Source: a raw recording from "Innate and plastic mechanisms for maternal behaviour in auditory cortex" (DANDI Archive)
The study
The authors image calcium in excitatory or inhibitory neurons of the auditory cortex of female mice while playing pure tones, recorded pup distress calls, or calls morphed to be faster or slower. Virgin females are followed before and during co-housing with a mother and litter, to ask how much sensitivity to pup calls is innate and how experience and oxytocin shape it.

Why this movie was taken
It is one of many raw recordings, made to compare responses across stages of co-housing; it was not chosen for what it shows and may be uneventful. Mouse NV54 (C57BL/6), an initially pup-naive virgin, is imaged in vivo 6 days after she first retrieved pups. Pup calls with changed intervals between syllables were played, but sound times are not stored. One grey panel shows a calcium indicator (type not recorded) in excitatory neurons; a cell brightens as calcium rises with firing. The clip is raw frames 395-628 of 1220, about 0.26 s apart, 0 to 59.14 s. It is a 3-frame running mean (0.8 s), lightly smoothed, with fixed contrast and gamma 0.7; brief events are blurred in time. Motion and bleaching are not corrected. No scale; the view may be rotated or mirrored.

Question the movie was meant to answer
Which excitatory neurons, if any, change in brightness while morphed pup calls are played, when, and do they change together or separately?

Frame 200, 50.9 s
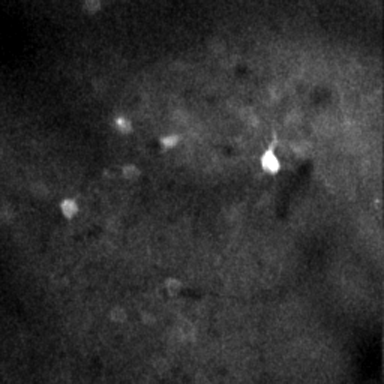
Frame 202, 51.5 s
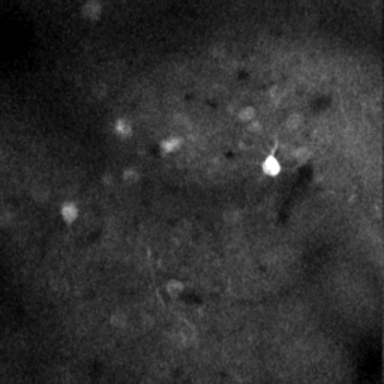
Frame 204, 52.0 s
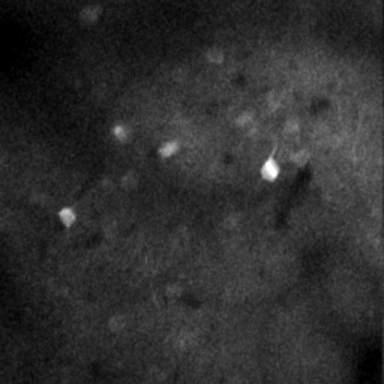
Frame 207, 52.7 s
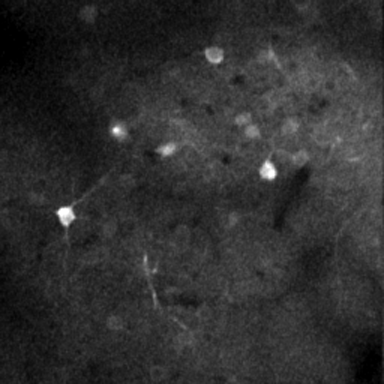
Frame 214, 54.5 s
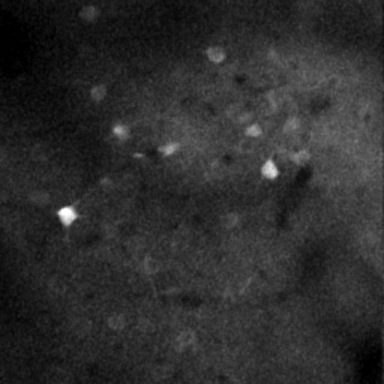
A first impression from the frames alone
The roughly 10 s rhythm of the first neuron seems weakened or delayed just after tissue movement. Seen: strong rises start near 1.5, 11.4, 21.8, 32.6 and 42.2 s, so another is due near 52 s. The tissue is displaced at 50.4-52.0 s. The soma then brightens only modestly at 52.7-54.5 s, and the strong burst with its lit process starts near 55.6 s, about 13 s after the last. Either the due event was weak and the 55.6 s burst is extra, or the event was late. Established: movement and arousal can suppress auditory cortical responses. Inference: if the rhythm follows sound, animal movement may have reduced this response; if it is intrinsic, movement may have reset it. Returning focus could itself create the modest rise.

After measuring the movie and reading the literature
Neuron may keep its beat after tissue moves
One brain cell that brightens about every 10 seconds did so again close to its due time after the tissue moved, weakly at first and strongly about 4 seconds later, which fits a response to regularly repeated sound better than a delayed rhythm, although the image was just coming back into focus at the first rise.

What could not be tested comes first: sound times are not stored, the full recording is unavailable, depth cannot be corrected from one plane, and the clip ends before another cycle would show whether the old schedule resumed.

The first reader proposed that tissue movement weakened or delayed a neuron firing about every 10 s. After registration, cell A begins to brighten at 1.51, 11.53, 21.79, 32.65, 42.27 and 52.35 s, 6 of 6 close to a 40-frame grid. The sixth came 1.0-1.8 frames earlier than the first five predict, whatever threshold is used. The weak first rise and strong burst near 56 s are real features, but the burst follows an earlier step in the same cycle, as later steps do in 4 of 4 unclipped cycles. A delay is therefore not confirmed.

The best support comes from the 24 h recording of the same field. A cell about 5 px from the predicted place, probably the same, starts after multiples of 40 in 6 of 6 cycles, without large displacement. Unguided detection found it to be the only locked ROI of 39 testable in six movies. A self-generated rhythm would not be expected to keep one phase relative to file start in two sessions, so playback timing is likely. That is inference. Most file lengths fit 40-frame trials; the tones file, 1450, does not fit 20+40n.

Results against: unguided detection did not find locking in the main movie, where clipping and late steps obscure first rises; there is no consistent population lock. The sixth onset coincides with focus returning. In one measure its first peak does not exceed the pre-movement maximum. In favour of a real event, A dims again at 54.3 s with steady depth scores and is brighter than in a frame of similar depth before the movement.

Whether movement weakened the first rise is open. The two smallest first rises follow the two displacements, but this is n=2. Of nine other sites measured, three (left cell, (217,59) and (269,58)) rise well above earlier levels at that moment, one regains its earlier level, and another stays lower. Suppression was thus not uniform; no wider claim is made.

The three-frame average can shift onsets by about one frame and mixes displaced with later frames; it cannot create a 40-frame spacing. Excerpting limits the clip to six cycles, and fixed contrast clips events 1-2.

Nearest known work opened is PMC10499203: locomotion changes sound responses in diverse ways. Trial variability (PMC12685297) and axial motion (PMC7318612) are also published. The source paper could not be read. What remains is an ordinary, probably sound-driven neuron with variable two-step responses.

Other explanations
1) Intrinsic rhythm reset or delayed by movement. For: if the 52.3 s rise is mostly refocusing, the true event starts near 54.5 s, about 2 s late. Against: second-step shape recurs without movement at 24 h (cycle at raw 400: rise, dip, second rise at +14; shifts at most 2.8 px), and the same phase in two files. 0.08.
2) Movement or arousal weakened an on-time response. For: events 4 and 6, the two after displacements, have the smallest first rises (chance 1/15); C stays below its earlier level (0.295 against 0.46). Against: n=2, the first displacement ended about 3.5 s earlier, calls may differ by trial, late rise strong. 0.12.
3) The 52.7 s rise is wholly refocusing. For: coincides with focus return; not above its pre-movement maximum in one measure; F also merely regains its earlier level (0.420 against 0.408). Against: dip at steady depth scores; 0.27 against 0.18 in depth-similar frames. 0.15. That defocus lowers the amplitude somewhat: about 0.5.
4) The 56 s burst is unrelated firing. It is later (+15) than later steps in events 3-5 (+7 to +10), but near those at 24 h (+14 to +16 in 3 of 6 cycles). 0.15.
These overlap and need not sum to 1.

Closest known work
Nearest: PMC10499203 (opened at passages). Same: excitatory neurons of mouse auditory cortex, two-photon, sound with movement; locomotion affects neurons diversely and on average reduces baseline-subtracted sound responses. Differs: measured running, many trials and cells. Left as new: nothing established; only an untested hint about early and late steps in one cell.
PMC13326863 (opened at passages): locomotion suppresses tone responses, whisking twitches do not.
PMC12685297 (opened at passages): high trial-by-trial variability to repeated sounds.
PMC7318612 (opened at passages): axial motion alters fluorescence; synapses, two colours.
PMC8387235 (opened, no match on search words): oxytocin neurons, no bearing.

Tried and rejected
Population onset counts at 40 frames: main p=0.65; NV54 24 h p=0.022, tones p<0.002, NV37 p=0.036, NV50 0.47, NV21 0.31, at differing phases. Derivative version: main 0.82, 24 h 0.21, tones 0.27, NV50 0.26, NV21 0.027, NV37 0.073. No consistent population lock. In that version A (0.79) and the 24 h cell (0.66) were each the best ROI of their movie, both phase 5.6. Cell matching in the tones movie gave no 40-frame rhythm near A's predicted place, identity uncertain. An automatic pick for A in the 24 h movie chose the neighbour at (244,109), so identity rests on position (predicted (252,120), locked ROI (251,125)) and matching vessels, not on a firm match. My earlier use of F as evidence against general suppression is withdrawn.

